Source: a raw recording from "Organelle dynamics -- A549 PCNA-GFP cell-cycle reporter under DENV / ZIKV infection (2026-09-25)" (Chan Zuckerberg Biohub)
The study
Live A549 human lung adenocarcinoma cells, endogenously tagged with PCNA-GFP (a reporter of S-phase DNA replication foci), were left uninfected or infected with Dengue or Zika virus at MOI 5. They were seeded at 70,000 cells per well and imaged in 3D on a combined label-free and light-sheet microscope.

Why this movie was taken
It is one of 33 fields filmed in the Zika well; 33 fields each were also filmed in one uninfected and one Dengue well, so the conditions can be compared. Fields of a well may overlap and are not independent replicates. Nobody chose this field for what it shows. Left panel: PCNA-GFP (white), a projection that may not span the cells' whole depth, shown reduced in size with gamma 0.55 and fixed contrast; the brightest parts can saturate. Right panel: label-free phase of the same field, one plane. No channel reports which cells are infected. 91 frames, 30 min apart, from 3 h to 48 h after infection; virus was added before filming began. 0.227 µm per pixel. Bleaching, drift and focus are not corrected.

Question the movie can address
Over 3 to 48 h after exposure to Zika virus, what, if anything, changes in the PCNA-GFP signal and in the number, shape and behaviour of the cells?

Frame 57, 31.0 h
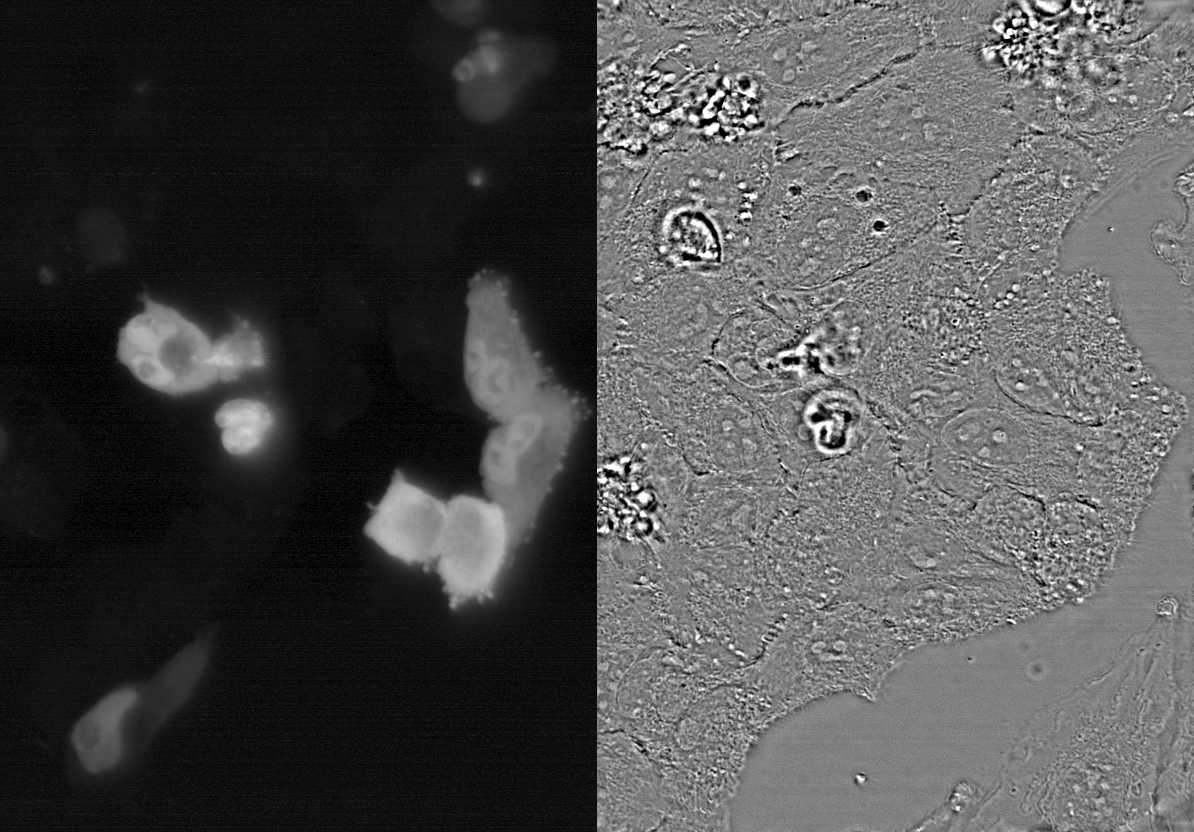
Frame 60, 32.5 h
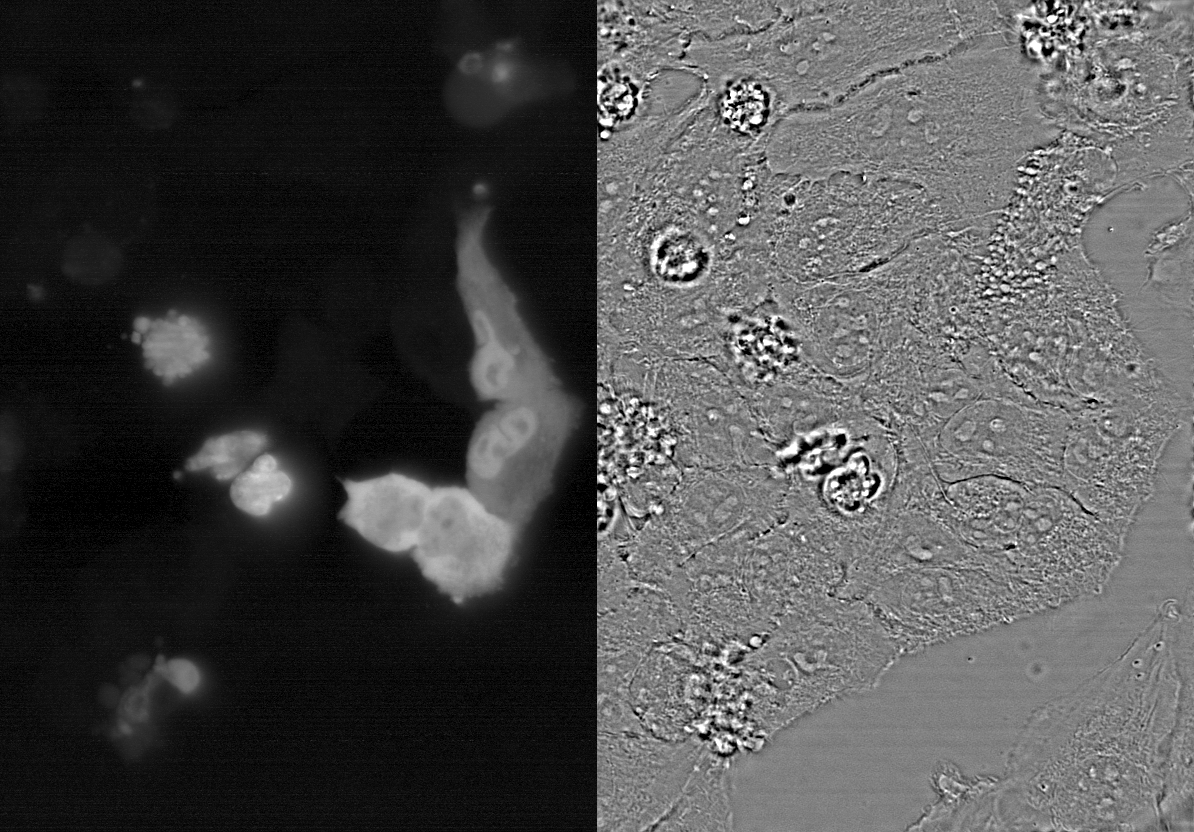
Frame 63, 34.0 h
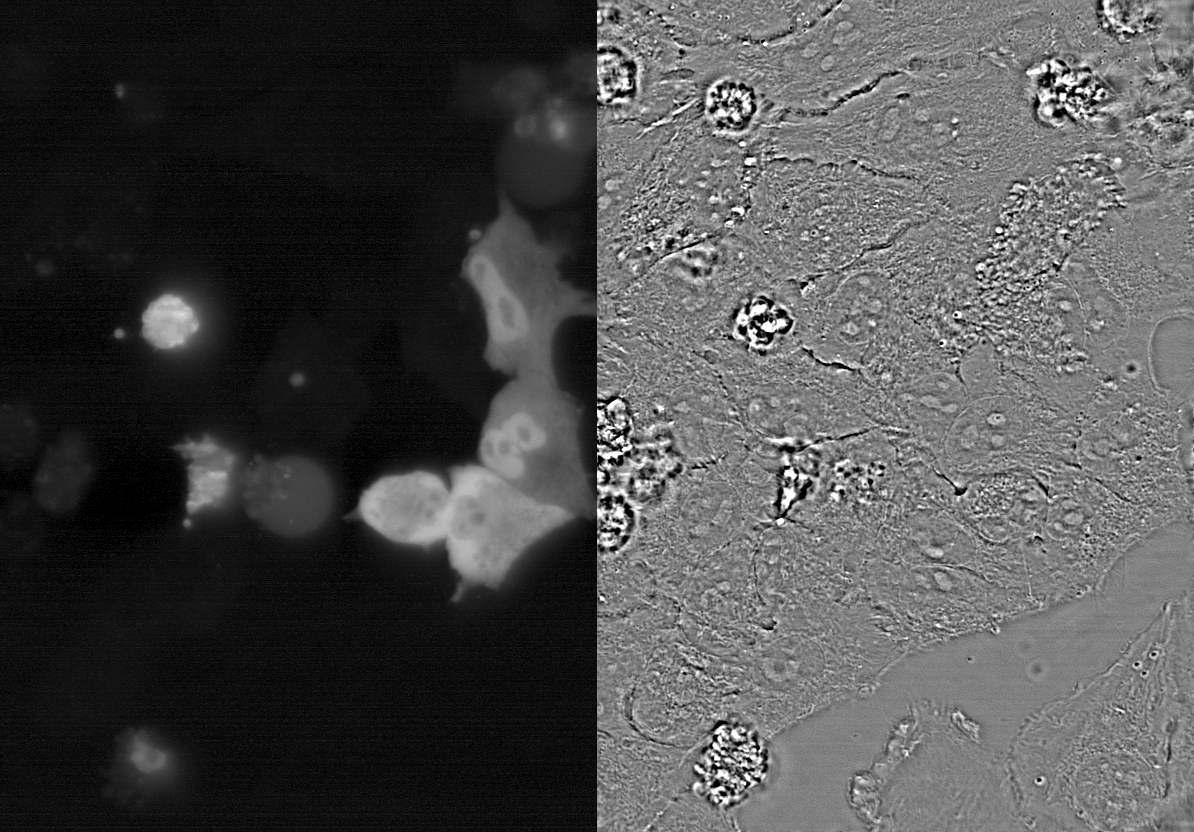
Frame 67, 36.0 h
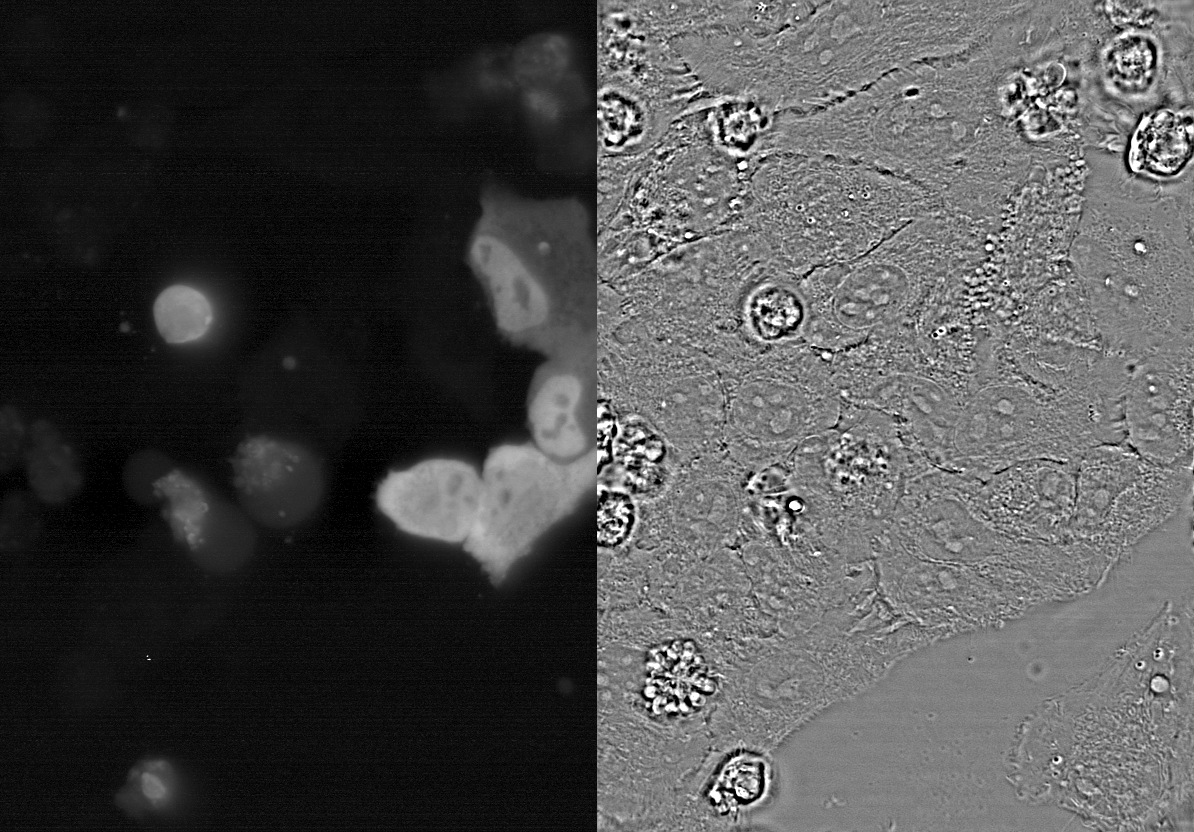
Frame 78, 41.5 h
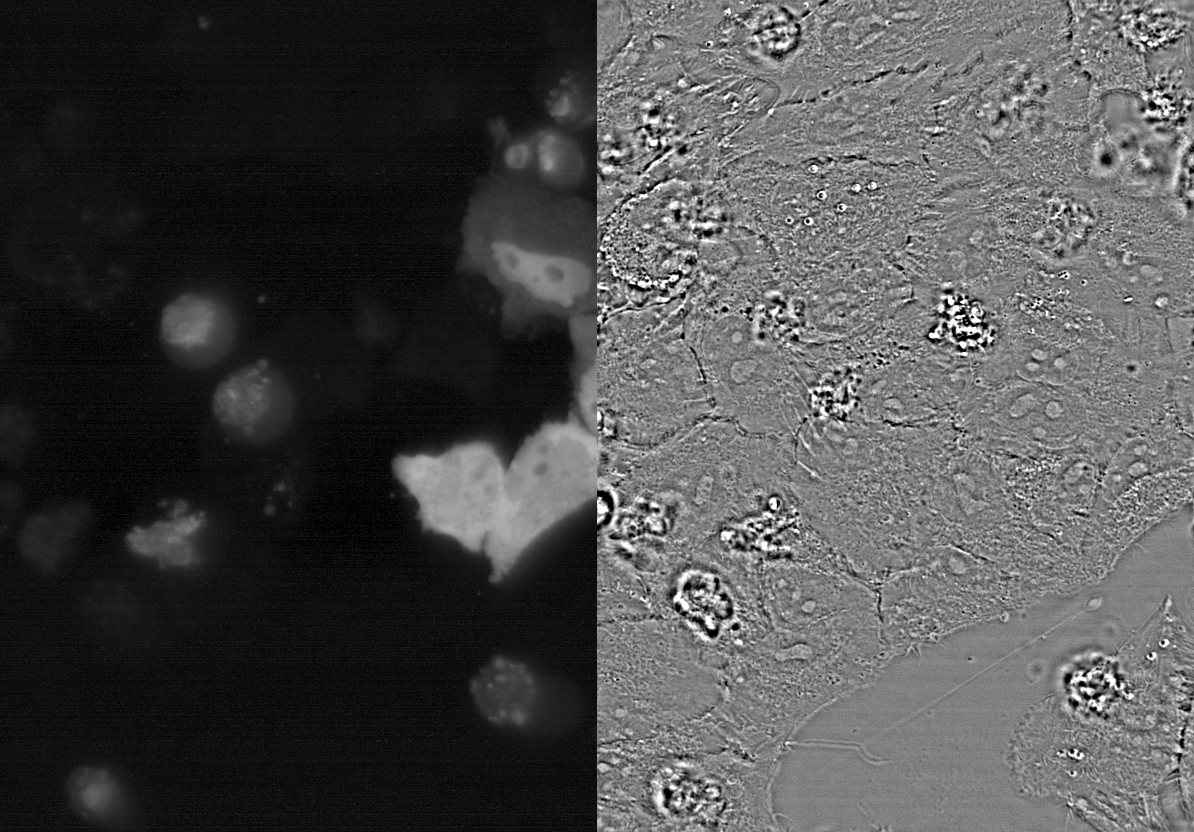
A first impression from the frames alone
Living daughters keep nuclear PCNA equal to or below cytoplasmic PCNA for about 17.5 h. Seen: both cells stay bright, attached and unfragmented with visible nucleoli, yet their nuclei are never clearly brighter than the cytoplasm, while the adjacent upper daughters enrich PCNA by 32.5 h. In phase their region looks like flat sheet without a rounded-cell halo, which somewhat weakens masking by thick cytoplasm, although the phase is one plane and the fluorescence a projection. Established: PCNA normally re-enters the nucleus soon after mitosis. Inference: impaired import, a leaky envelope or excess tagged protein.

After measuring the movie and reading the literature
Two Zika-exposed sister cells fail to re-concentrate PCNA
In a culture exposed to Zika virus, two sister cells from one division stayed attached and intact for about 17 hours but, in projected images, never looked clearly richer in the replication protein PCNA in the nucleus than in the cytoplasm; whether the virus caused this was not tested.

After an animal cell divides, PCNA that spilled through the cell at envelope breakdown normally returns to the new nuclei. I asked whether two lower daughters born near 30 h in this Zika-exposed field fail to do that. Three decisive tests could not be run: the raw 3D stack, an infection marker and an import or leak reporter. The cause is therefore open.

In the projection, 2 of 2 daughters of this one division keep nucleus-to-cytoplasm ratios of 0.89-1.08 from 32 to 48 h. A measure biased towards bright nuclei gives 1.03-1.27, with no upward trend. 'Not clearly above' is firm; 'below' is not. The cells stay attached and whole, with visible nucleoli. Regions were placed by hand, unblinded.

Comparison cells differ. Both upper daughters rose from about 1.4 to 1.85-2.3, and both mothers had risen from 1.7 to 3-3.8 one cycle earlier. All 11 uninfected daughters measured reached at least 1.5, five of them at 10.5-13 h after birth, when the pair here read 1.02-1.08. Against this, one crowded control cell stayed near 1.0-1.1 for about 8 h, and no control was followed to 17 h.

One of the upper daughters later lost most of its enrichment, from about 5 to 1.4 between 42 and 44.5 h, as nuclear signal halved and cytoplasmic signal nearly doubled, without visible rounding. It never reached 1, was back at 2.04 in the last frame, and showed a smaller fall by the ring measure. An abortive mitosis or a shift in depth is not excluded.

The long-lived form recurred in 0 of 3 other Zika fields. Dim daughter nuclei followed by death were seen in one of them and earlier in this field, while two daughters in another re-enriched. So Zika-exposed daughters do not fail in general. No Dengue field was opened.

Could the projection produce it? Partly. A maximum projection could not hide a brighter nucleus; an averaging or partial-depth one could flatten a modest excess in compact cells. The compact mother, with a bright nucleus in the same kind of image, argues against that as the whole story.

Failure of nuclear compartmentation remains the best explanation (about 50%), with infection inferred from an indented nucleus and a juxtanuclear mass. The nearest paper opened reports Zika-driven loss of TPR, Nup153 and Nup98 (PMC7354628); another reports PNKP moving to the cytoplasm. What would be new is PCNA and the live timing, from a single division. The record has no paper.

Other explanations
1. Projection hides a modestly enriched nucleus (about 20%). For: the projection type and depth are unknown; A/B are compact and bright; the biased metric gives up to 1.27. Against: the compact, bright mother still showed a bright nucleus; nucleoli are visible as dark spots, so nucleoplasm contributes to the projection.
2. Slow re-entry or a quiescent, crowded state (about 20%). For: control p2 stayed at about 1.0-1.1 (ring metric) to about 8 h. Against: it was 1.54 at 11.5 h, A/B were 1.02-1.08 at that age and did not rise by 15-17 h; but no control was followed that long.
3. Early, slow death (overlaps the best explanation). For: the other dim-nucleus daughters died. Against: A/B kept their shape for 17 h; their fate after 48 h is unknown.
4. Excess tagged protein or clone difference (about 5%). Against: the same lineage reached 3-3.8 one cycle earlier.
5. Bleaching, saturation (under 5%): not supported.
6. For U1 only: aberrant mitotic entry, or nucleus shifting out of the projected depth. Neither is excluded; rising cytoplasm and steady neighbours (0.36-0.38) speak against a pure focus change.

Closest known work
Nearest opened: PMC7354628 (passages). Zika and Dengue reduce nucleoporins (Zika: TPR, Nup153, Nup98 at 24 h) via NS2B3 in Huh-7, and several nuclear proteins are noted to relocate to the cytoplasm. Same: disturbed nuclear compartment on a similar timescale. Differs: fixed cells and blots, no post-mitotic tracking; PCNA is not mentioned in the passages read.
PMC9093132 (opened at passages): Zika relocates PNKP from nucleus to cytoplasm at replication factories, with mitotic catastrophe. Same: cytoplasmic shift of a nuclear DNA-maintenance protein. Differs: PNKP, neural progenitors, fixed; here PCNA is diffuse, not gathered at the juxtanuclear mass.
Not opened (abstract openings only): PMC5180086 (mitosis abnormalities in Zika-infected progenitors); PMC13288479 (replication vesicles clustered beside the nucleus in A549); PMC8310216 and PMC3737158 (picornavirus nucleoporin effects).
Left as new, if real: PCNA as the protein and the live, post-division timing, from one division.

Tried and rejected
- Saturation and bleaching: no saturated pixels at the sampled F56-91 frames; neighbours steady while U1 changed.
- 'Nuclear PCNA below cytoplasm' in A/B: not upheld; ratios centre on 1.0, biased metric 1.03-1.27.
- 'Zika daughters in general fail': rejected; U1, U2 and two C_4_0031 daughters re-enriched.
- 'U1 empties completely and permanently': rejected; 1.26-1.49, then 2.04 at F91.
- Ring metric on the lower mother at F52 (0.37) missed the nucleus; discarded.
- U2 after F63 (1.11, 1.04): ring includes bright neighbours; discarded.
- Control p2 at F77 (0.97 ring; 1.09 re-placed): kept as counter-evidence, since crowding can mimic the effect for hours.

